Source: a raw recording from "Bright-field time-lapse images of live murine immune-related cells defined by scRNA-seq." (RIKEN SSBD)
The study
The depositors filmed single live mouse cells, then isolated each with an automated cell picker and assigned its type by single-cell RNA sequencing. One set covers three cell lines (T cell, leukemia, hematopoietic progenitor), the other primary blood mononuclear cells. The collection pairs label-free movies with sequencing-defined cell types.

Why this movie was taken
It is one of many recordings in the three-line set, not chosen for any event. The cell was assigned to the T cell line; the lines were probably imaged as a mixture (inferred from the file name). Greyscale bright field, Nikon Ti2-E, 20x objective, one focal plane, no fluorescent marker; brightness is optical contrast and depends on focus. 30 frames, 1 min apart, 0 to 29 min. Single panel, 32 x 32 µm, 0.08 µm per pixel as shown, enlarged 4x from 100 x 100 pixels, so fine detail is limited. Contrast is fixed; no frames were dropped or averaged. The crop appears re-centred on the cell in each frame, so travel across the dish cannot be read, and neighbours or debris may shift because the crop moves. Any other cell is of unknown type. No treatment is recorded; medium, temperature and substrate are unknown.

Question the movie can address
How do the cell's outline, size, internal texture and any contact with neighbours behave over 29 min, and what, if anything, changes?

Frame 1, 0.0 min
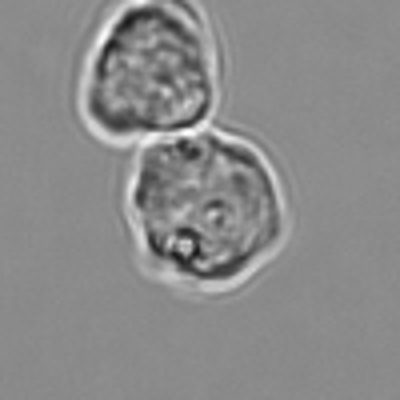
The tracked cell is a cultured T-lineage cell, assigned to the T cell line by later sequencing. T cells carry a large nucleus in a modest rim of cytoplasm, under a membrane backed by a contractile actin-myosin cortex. Cortical tension rounds the cell, local actin growth or weakening of the cortex pushes out protrusions or blebs, and surface adhesion molecules let lymphoid cells stick to one another. With no stimulus recorded, the movie probes this resting behaviour: how steady the shape, organelles and contact are over half an hour.

At the start the cell looks intact, with a continuous refractile edge and a structured interior. It spans about 12–13 µm to that edge, large for a T cell and consistent with a growing line rather than a small resting lymphocyte. Its outline is slightly angular, so the cortex is not holding it as a perfect sphere. A broad, smoother region with a compact central body is probably the nucleus and a nucleolus. Beside it, close to the membrane, sits a strongly refractile inclusion, perhaps a lipid droplet, vacuole or lysosome cluster; smaller dark granules lie near the neighbour. That neighbour, of unknown type, abuts the cell along a flattened face, which suggests adhesion, though passive crowding or a recent division could look the same.

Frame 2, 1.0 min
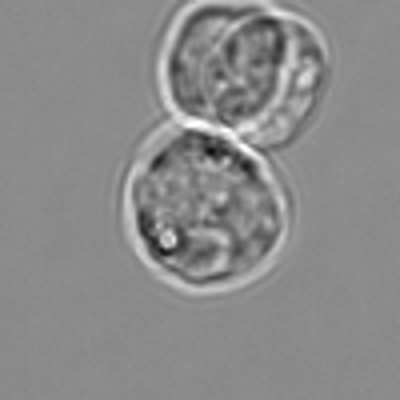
The T cell rounds up within a minute: its angular flanks become smoother and more convex, while its overall span changes little. Cortical actin-myosin tension probably redistributed around the cell, though a slight roll or focus change could contribute. Next to the contact, a pale, granule-free band now separates the outer edge from the darker interior, possibly a thin actin-filled protrusion or shallow bleb, or just a cell margin lying at another depth.

The cells stay attached, but the contact extends further around the T cell on one side as the neighbours shift. Crossing outlines now suggest two neighbours overlapping at different heights, and the extra edge at the start may have been the second one. The dark granules remain beneath the contact and the refractile inclusion stays near the opposite membrane, but both have moved about 2 µm, turning roughly 20° around the cell in the direction the neighbours swung. The T cell may therefore have been dragged partway round through the contact, without turning over. The ringed body I called a nucleolus is no longer clear and an oval profile appears nearer the far edge, so that identification is uncertain.

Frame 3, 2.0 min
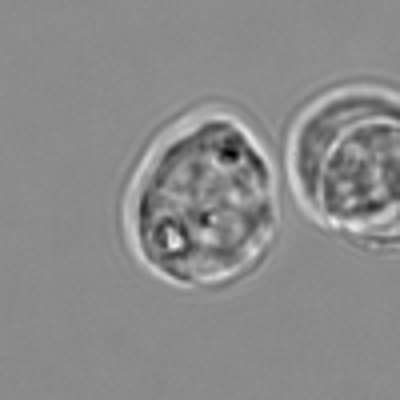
The T cell has come away from its neighbours within a minute, so the contact was easily broken. A narrow strip of medium, about 1 µm, now parts the facing membranes, with no tether visible in this plane. This weakens the case for firm adhesion or a recent division. The overlapping neighbours have swung far around the T cell, while its granules follow by only about 20° and its inclusion does not, so the neighbours mostly moved around it rather than turning it with them. Crawling, drift or fluid flow could each explain that.

The T cell has also lost its rounder outline, narrowing to a blunt peak near the former contact, where a dark granule remains. The peak may be a relic of membrane pulled during detachment, or new cortical remodelling. The pale, granule-free band persists along one flank without a neighbour, so it belongs to this cell, probably as an organelle-poor margin or shallow protrusion. The inclusion looks less compact, perhaps through a focus change.

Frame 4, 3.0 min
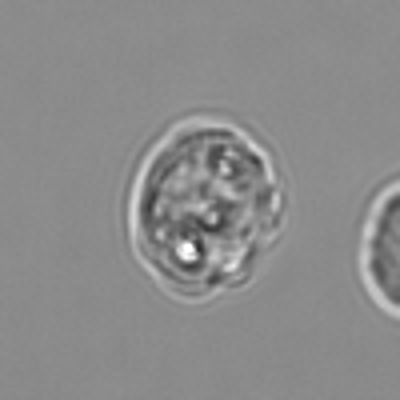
The T cell is remodelling its surface: the blunt peak left after detachment has smoothed away, while the flank facing the departing neighbours has broken into two or three shallow lobes, each a few micrometres across, with notches between them. Such lobes could be small blebs, where pressure lifts membrane from a locally weakened cortex, or actin-driven ruffles; one frame per minute cannot separate the two. The pale, granule-free margin on the opposite flank has thinned, so it was probably a changeable protrusion or cell edge, though focus may contribute.

The gap to the nearest neighbour has widened from about 1 to 6 µm, so the cells remain separated and nothing visible restrains them. Only one neighbour's edge is still in view.

The refractile inclusion keeps its place but now appears compact and bright, while the dark granule near the former peak has become a mixed dark and bright patch. These paired changes suggest a shift in focal depth or slight tilt rather than new organelles.

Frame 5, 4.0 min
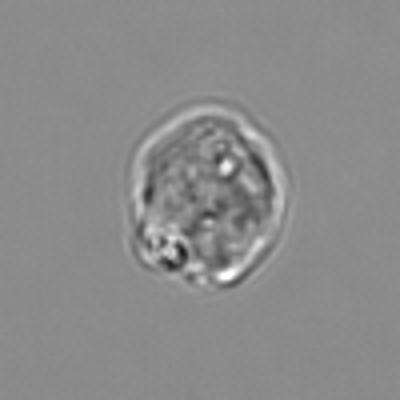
The T cell moves its surface activity to another part of its margin. The lobed flank near the former contact smooths into an almost continuous curve, with its notches gone, so those lobes lasted about a minute or less. Cortex reassembly and retraction of blebs would fit, as would flattening of actin ruffles. Meanwhile the margin beside the refractile inclusion draws in by about 2 µm and becomes notched, leaving a small lobe around that organelle cluster, while the opposite end bulges slightly outward. Local cortical contraction could push cytoplasm this way, but tilt could mimic part of it.

The inclusion now resolves into a cluster of dark and bright bodies close to the membrane, favouring several vesicles or droplets over one. Focus probably contributes, since a granule near the other end becomes brighter and sharper. The overall span stays similar, arguing against obvious swelling or shrinkage. No neighbour remains in view, so this remodelling continues without visible contact.

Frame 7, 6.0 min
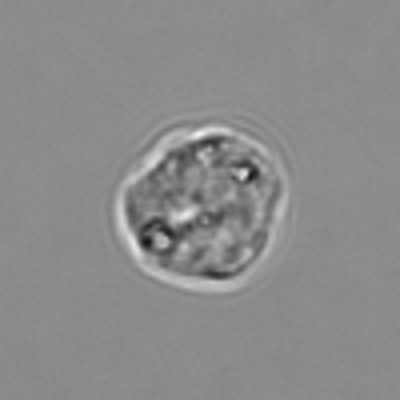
The T cell rounds up, then begins deforming again at different sites. In the first minute it shortens along its former long axis from about 14 to 13 µm and widens by nearly 2 µm, from about 11.5 to 13 µm. The notches around the inclusion fill in, leaving that organelle inside a smooth margin. Cytoplasm was probably redistributed by cortical tension, rather than the cell swelling. By 6 min the flank on the same side as the inclusion flattens, with a shallow notch, and the opposite flank draws slightly inward. These dents again look short-lived and local, as if cortical contraction shifts from site to site, with no neighbour visible.

The inclusion now forms a single dark-rimmed body, 2–3 µm across, weakening my reading of several vesicles; a large vacuole or droplet fits better, though focus alters its appearance. The inclusion and far granule stay at opposite ends, arguing against tumbling. A row of small bodies now crosses the centre, possibly organelles beside a nuclear fold.

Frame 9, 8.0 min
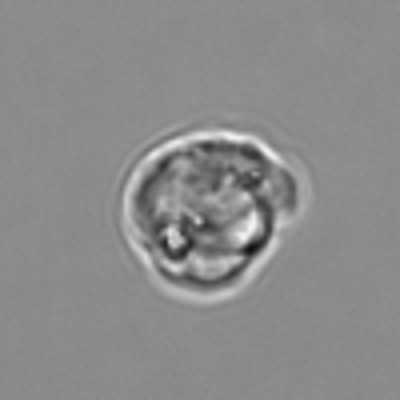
The T cell pushes out its most distinct protrusion so far. At 7 min it was angular but had no separate lobe; by 8 min a rounded lobe, about 2 µm high and 5 µm across its base, bulges from the end holding the far granule, with a sharp notch on one side. The main body narrows by about 1 µm and its angular flanks smooth, so contraction probably drove cytoplasm out through a weak patch of cortex. The lobe's smooth, granule-poor interior and quick appearance favour a bleb over a ruffle, though neither actin nor the moment of initiation is visible.

A pale crescent also forms along the margin next to the inclusion, with a dark line separating it from the interior. It could be a second bleb with old cortex at its base, or a fold seen at another depth. A brighter crescent lies deeper, beneath the lobe's notched side and bounded outside by a thick dark arc, probably another fold or clear pocket. The inclusion and far granule remain at their opposite ends, outside these clear regions, but the central row of bodies is gone, weakening my nuclear-fold suggestion.

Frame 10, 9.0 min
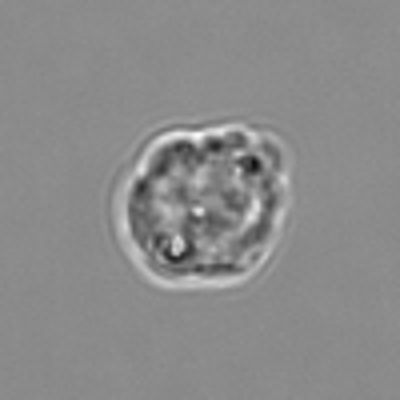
The T cell takes back most of the membrane it had pushed out and breaks into smaller protrusions elsewhere. The broad lobe beside the far granule has shrunk to a low, pale bump, with its deep notch almost gone. The clear crescent next to the inclusion has collapsed, the margin there flattening and drawing in by roughly 1–1.5 µm. Loss within a minute fits bleb retraction, in which actin and myosin reassemble under the membrane and pull it back. It also favours a bleb over a lasting fold for the crescent, although focus could hide part of either structure.

Meanwhile the previously smooth opposite flank becomes scalloped into several lobes about 1–2 µm across, so activity has spread over more of the cortex. These may be small blebs or ruffles.

The inclusion and far granule stay at opposite ends. The granule now appears as one compact dark body, probably through focus. The cell edge remains continuous, with no sign of rupture.

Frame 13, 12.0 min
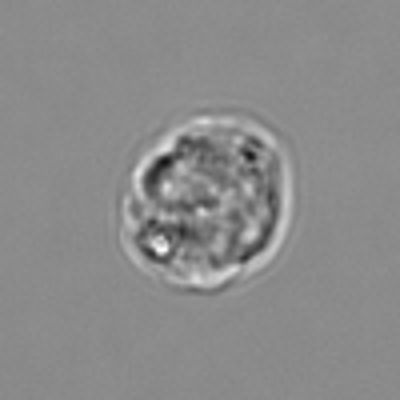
The T cell clears one set of protrusions and starts another at the opposite end. By 10 min the scalloped flank has smoothed into an angular outline with a blunt corner to one side of the far granule, so those scallops lasted about a minute. At 11 min the corner has rounded off, and a notch with a low, pale lobe appears beside that granule. By 12 min the notch has filled, but the margin next to the inclusion is indented, with a small clear lobe of roughly 1–2 µm across the gap. Another granule-poor bulge rims the adjacent side.

Their clear contents fit small blebs, with cortical contraction probably shifting between sites, though ruffles seen edge-on remain possible. The overall span stays near 13–14 µm, arguing against marked swelling.

The inclusion and far granule still mark opposite ends, so the cell has not tumbled. The granule now resolves into several small bodies, so my "one compact body" was probably a cluster blurred by focus.

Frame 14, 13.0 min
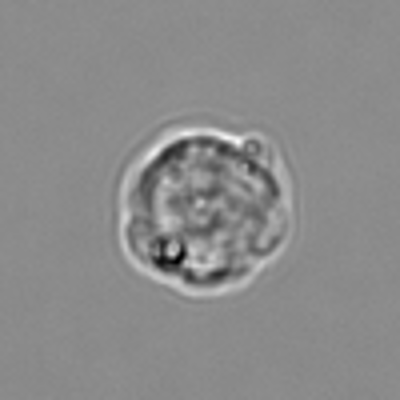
The T cell now carries several protrusions at once, where at 12 min they were fewer and smaller. The gap beside the inclusion has filled, and a clear lobe about 3–4 µm long separates that organelle from the outer edge. A second pale pocket bulges from the opposite flank, and a thin-walled lobe caps the far-granule end. Dark arcs lie inside parts of this new margin, as expected if membrane has lifted away from the cortex. This strengthens the case for blebs over ruffles, although overlapping folds could look similar. The overall span stays near 13–14 µm, so cytoplasm was probably redistributed without marked swelling.

A ringed body just over 1 µm across now sits in the far-end lobe, outside the dark arc, with a dark granule still inside. It may be a vesicle from the granule cluster carried into the bleb, or a tiny bleb of its own; its release is not visible. The inclusion, now strongly dark-rimmed, probably changed through focus.

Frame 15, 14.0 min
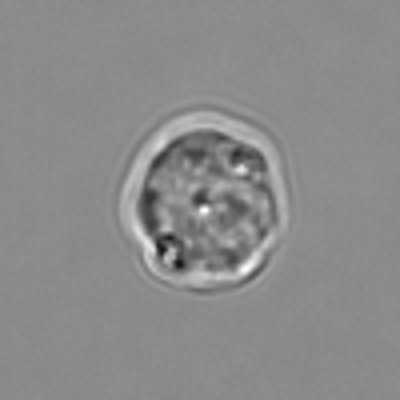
The T cell pulls in or merges its separate lobes within a minute. The pocket on the flank and the thin-walled lobe around the far granule are no longer distinct, and the granular interior now has a rounder boundary, near where the dark arcs lay at 13 min. This fits cortex rebuilding under the blebs and drawing them back. A pale, granule-poor rim about 1–2 µm wide surrounds much of the cell. Neighbouring blebs may have merged into it, but a focus shift could broaden the edge halo the same way, so it does not show swelling.

Beside the inclusion, two shallow notches bound a broad, clear cap, probably a low protrusion persisting or forming there.

The ringed body no longer stands outside the interior, and a bright and dark body lies just inside that end. No free vesicle is visible, so retraction with the bleb seems likelier than release. The sharper central spot and the more open inclusion probably reflect focus too.

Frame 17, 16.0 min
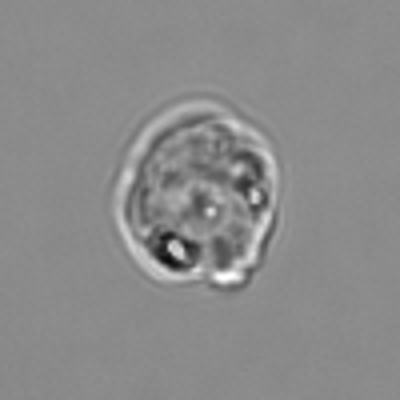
The T cell keeps shifting its protrusions, ending with a small, sharply pinched knob. At 15 min it is almost three-cornered: a broad lobe bulges beside the inclusion, bounded by an indented flank, leaving that organelle further from the nearest margin. By 16 min this flank is smoothly convex again and the inclusion lies close to the membrane. Local contraction probably squeezed cytoplasm into the lobe, then the cortex drew it back.

The clear cap has given way to a knob about 3.5 µm wide and 1 µm high, with a notch at its neck. Its abrupt edge fits a bleb through a narrow weak patch of cortex, though a small ruffle is possible. The pale rim thins mainly along the far-granule flank; this unevenness suggests that focus alone did not produce it.

The far granules now form two ringed bodies strung along the membrane, one near the old site and the other about 2 µm further round, so the cluster probably spread, slid or tilted into view. Inclusion and granules still lie on opposite sides, arguing against tumbling.

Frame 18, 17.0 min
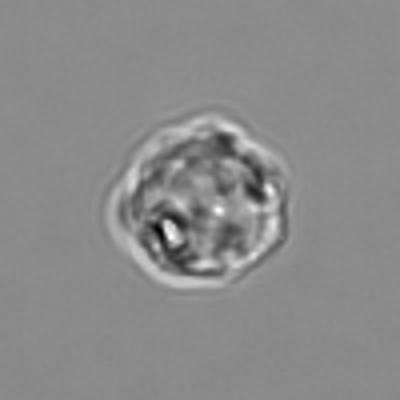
The T cell reabsorbs its pinched knob within a minute and redistributes its cytoplasm. It shortens from about 14 to 13 µm while widening from roughly 12.5 to 13.5 µm, so contraction around the cortex probably shifted material without marked swelling. The cell is not much rounder for this, because its longest axis has swung rather than vanished. The notch at the knob's neck has filled in. A bright sliver edged by a dark line now lies inside the margin there, perhaps the retracting bleb or a membrane fold enclosed as the neighbouring edge spread.

The new outline is faceted rather than smooth. Low, pale bulges rim the flank beyond the inclusion and the margin outside the far granules, with dark arcs beneath parts of them. Shallow blebs over the cortex would fit, though ruffles remain possible.

The inclusion lies further from the edge, and its core looks longer, with a smaller bright body alongside. That revives the possibility of a cluster rather than one vacuole, although tilt or focus could produce it. The far granules keep to the opposite side, so the cell has not tumbled.

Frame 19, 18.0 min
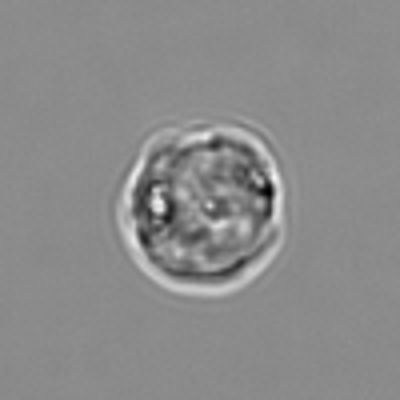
The T cell draws in its scattered surface bulges and gathers into a rounder body, narrowing by about 1 µm along its wider axis. The faceted margin around the far granules becomes a smooth curve, and the low bulge beyond the inclusion shrinks, as expected if cortical actin and myosin reassemble and pull shallow blebs back.

Rounding is incomplete. A clear crescent up to about 2 µm wide now lies along the margin between inclusion and granules, with a continuous dark arc at its inner boundary and a notch at one end. Neighbouring blebs may have merged there, with the arc marking old cortex, although a flat ruffle or focus-broadened edge could look similar. The enclosed sliver is gone, absorbed or out of focus. A small, pale lobe also stands out on the opposite side.

The inclusion shifts about 2 µm along the periphery while the far granules hardly move. Within this minute, cytoplasmic flow or local deformation therefore fits better than whole-cell rotation. Yet the granule cluster had already shifted about 30° in the same sense by 16 min, so the two sides may be turning in staggered steps, and tilt could contribute.

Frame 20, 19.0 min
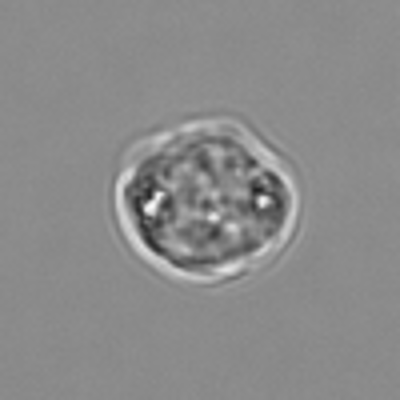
The T cell gives up its rounding and stretches along the axis joining the inclusion to the far granules. It lengthens there from about 13 to 14 µm and narrows across by about 0.5 µm, so cytoplasm was probably redistributed without clear swelling. The end beyond the granules bulges outward while the granules move only about 1 µm, leaving them about 1.5 µm deeper. Unlike the earlier clear blebs, this bulge contains textured cytoplasm, so broad deformation of the cell body fits better than membrane lifting off the cortex.

The large clear crescent thins to about half its width and its end notch fills in, as expected if a bleb retracts; a short bright sliver edged by a dark line remains, perhaps folded membrane. On the opposite side, the pale lobe broadens and a second clear cap forms, with a shallow dent between that cap and the granule end. Contraction may therefore have shifted across the cell, though focus could alter these rims. The inclusion's core now looks like two joined bodies, favouring a cluster.

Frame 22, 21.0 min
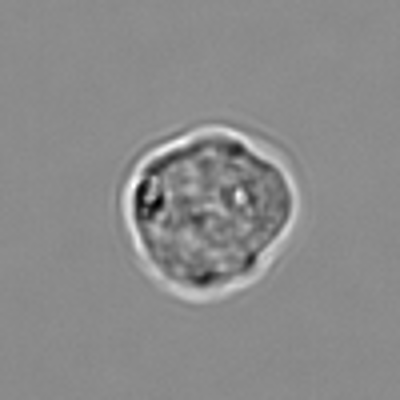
The T cell loses its long axis and builds a broad lobe at the granule end. By 20 min the stretch relaxes from about 14 to 13.5 µm and the clear caps flatten into a continuous rim, as expected if cortex rebuilds and draws shallow blebs in. By 21 min the cell has widened across that axis from about 12 to 13 µm while keeping its length, so it is about as wide as it is long; cytoplasm was probably redistributed, partly from other depths, rather than gained.

Two shallow dents, each with a dark patch beneath, now flank the lobe, perhaps where the cortex is contracting or folded. The lobe holds finely textured cytoplasm, and the far granule lies about 4.5 µm from the edge, against under 3 µm at 19 min. This extends the whole-body bulging seen then, although tilt or a different granule in focus could contribute.

At 20 min a bright arc bounds an oval region between the organelle groups, possibly a nuclear edge or fold; it is lost by 21 min, so focus may explain it. The inclusion moves closer to the membrane.

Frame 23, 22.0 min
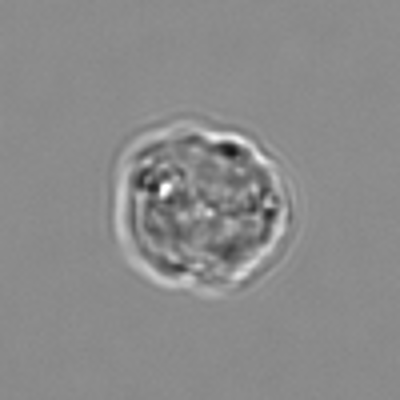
The T cell shifts its outline relative to its contents and becomes rounder, about 13–13.5 µm both ways. The lobe at the granule end stops being distinct, mainly because one of its flanking dents fills; the cell's length along that axis hardly changes. Granular bodies now sit about 1.5 µm from that edge, against 4.5 µm a minute ago, and the inclusion lies deeper from its own margin. Either cytoplasm and organelles flowed toward the lobe, or the lobe was drawn back while the opposite margin spread by the same amount; different granules may also have come into focus. A dark patch persists beneath the filled dent, so it may be a lasting cortical fold or organelle.

Beside the inclusion, a clear margin about 1.5 µm wide now follows the flank, with a second contour parallel to the edge. A shallow bleb over older cortex would fit, but a membrane fold or tilt could also double the edge. A notch and small lobe mark its far end.

The inclusion resolves into several dark and bright bodies, again favouring a cluster over one vacuole.

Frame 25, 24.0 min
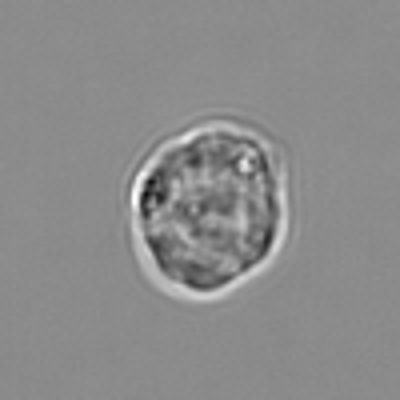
The T cell reabsorbs most of its surface bulges and becomes a compact, smooth oval. It narrows from about 13 to 12 µm across the inclusion–granule axis and reaches about 14 µm the other way, so the contraction is mainly along one axis. Part of the cytoplasm may have moved out of the focal plane.

At 23 min the cell is dome-shaped, with one flattened flank and a blunt corner beside it. A thick dark arc outside the granules suggests stretched or folded cortex. By 24 min the arc, the corner and the doubled contour beside the inclusion are gone, leaving an even rim, as expected if the cortex rebuilt beneath the blebs and drew them in.

The inclusion settles against the membrane. The far granules shift about 4 µm along the opposite side, and the inclusion moves about 1.5 µm in the same rotational sense, opposite to the turn seen between 14 and 19 min. I had favoured local flow over rotation; partial turning combined with internal rearrangement now looks plausible. The dark patch I called lasting has faded or moved, weakening the persistent-fold reading.

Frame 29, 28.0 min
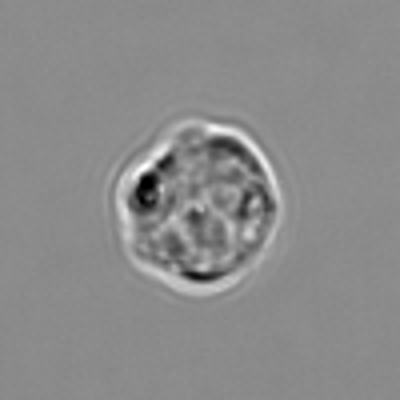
The T cell cannot hold its compact oval and resumes blebbing. At 25 min a clear crescent with a doubled edge lifts beside the far granules. It is gone by 26 min, leaving a broad dome and a blunt corner, and by 27 min the cell is nearly round, about 13 µm. At 28 min a low lobe about 2 µm wide rises between inclusion and granules, while the flank by the inclusion flattens. Each step takes about a minute, as expected if cortex weakens locally, then rebuilds and pulls membrane back.

The far granules slide 3–4 µm back along the membrane, undoing most of the shift seen by 24 min, but the inclusion stays near its original place after a brief shift. This weakens my partial-turning idea for these minutes: internal flow or deformation fits better.

The inclusion darkens and looks more compact, probably through focus. A small central body persists from 25 min, while pale lines around it change from a ring to a branching network. Nuclear folds or cytoplasm between organelles could produce them, but focus prevents a firm identification.

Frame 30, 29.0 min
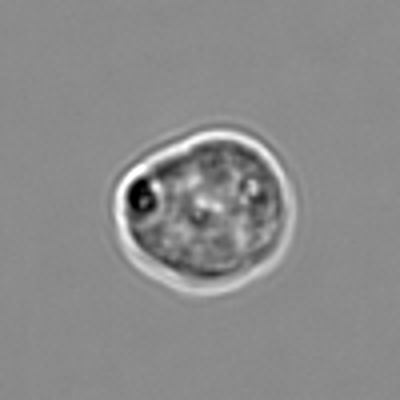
The T cell draws in its low lobe and stretches again along the inclusion–granule axis, from about 13 to 14 µm, while narrowing across it from just over 13 to 12.5 µm. Cytoplasm was probably redistributed without marked swelling. The retracting lobe leaves a long, slightly dented flank tapering to a blunt corner around the inclusion. At the opposite end, the margin advances just under 1 µm beyond the granules with textured cytoplasm behind it, as at 19 min, so broad cortical contraction fits better than another clear bleb.

The dark arc opposite the lost lobe thins, but a pale rim persists outside it. The central body remains as the branching lines give way to mottling, so those lines were probably focus-dependent rather than a stable nuclear feature.

The movie ends with an intact cell, free of visible neighbours and still remodelling its surface, without visible division, rupture or sustained polarity. Whether it grips the dish cannot be seen. The cause of this activity, whether intrinsic or culture stress, remains unknown.

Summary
A T cell holds its shape by balancing cytoplasmic pressure against a contractile actin-myosin cortex. Where the cortex weakens, pressure can lift membrane as a bleb, and rebuilt cortex then draws it back. This T-lineage cell starts against a neighbour, turns slightly as that contact shifts at 1 min, separates by 2 min and has no neighbour in view from 4 min. Its surface then keeps changing: a distinct lobe rises at 8 min and mostly retracts by 9; several clear protrusions appear at 13 min and merge or withdraw by 14; a pinched knob forms at 16 min and is gone by 17. Broader deformations, with textured cytoplasm behind the edge, appear at 19, 21 and 29 min. The cell becomes a compact oval at 24 min but soon deforms again. A refractile inclusion and a granule cluster stay on roughly opposite sides. The cell ends intact, without division or sustained polarity. Bleb mechanics are inferred, since neither actin nor myosin is labelled. In other cells blebs expand within 10–30 s and retract over 1–2 min (PMC4632591), so one frame a minute can miss whole expansions.

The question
The movie answers this partly. The outline changes clearly, mostly within a minute (8–9, 13–14 and 16–17 min), and contact is clearly lost between 1 and 2 min. Size shows no trend: traced along the bright rim, the cell stays mostly 12–14 µm across and its outlined area stays near 130 µm² from start to end, varying by about 10% either way. Volume is unknown. Internal texture is answered least well. The inclusion and granules persist, but focus alters their appearance, and nuclear lines were not stable. Why the neighbours separated, and whether the cell migrated, cannot be told.

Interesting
First, the cell remodels repeatedly without visible contact. Another isolated cell of the same line also throws out and withdraws rounded lobes, whereas a leukemia-line cell in the same set keeps thin ruffles and spikes near one end. This favours behaviour shared by the T line or its culture over an accident of this cell, though only a few cells were compared. It could be intrinsic cortical instability, amoeboid motility without traction, or shared stress. In primary T cells, partial loss of the actin nucleator Arp2/3 lowers cortical tension and causes blebbing (PMC7028084), so a sparse branched-actin cortex is one possible cause. I am confident of the remodelling, moderately confident of blebbing and unsure of the cause. Imaging actin and membrane every second, inhibiting myosin and adding annexin V with a viability dye would test these.

Second, the inclusion and granules turn around the cell in steps. Both turn about 20° in the first minute, with the neighbours, and about 45° in the same sense between 14 and 19 min; the net turn from first to last frame is about 75–85°. Between, they move unequally, and between 22 and 28 min the granules swing about 50° the other way and back with little movement of the inclusion. This supports stepwise partial rotation with local rearrangement. Confidence is moderate, because granule identity is uncertain. Three-dimensional tracking of nucleus, organelles and surface beads would separate whole-cell from internal turning.

Third, a small body recurs near the cell centre in many frames, for example at 5, 14, 26 and 29 min, but in others, such as 1, 11 and 24 min, nothing there stands out from the surrounding texture. It could be a nucleolus or another organelle near the turning axis, or a focusing effect of the rounded cell. Confidence is low; DNA, nucleolar and centrosome markers with a focus series would decide.

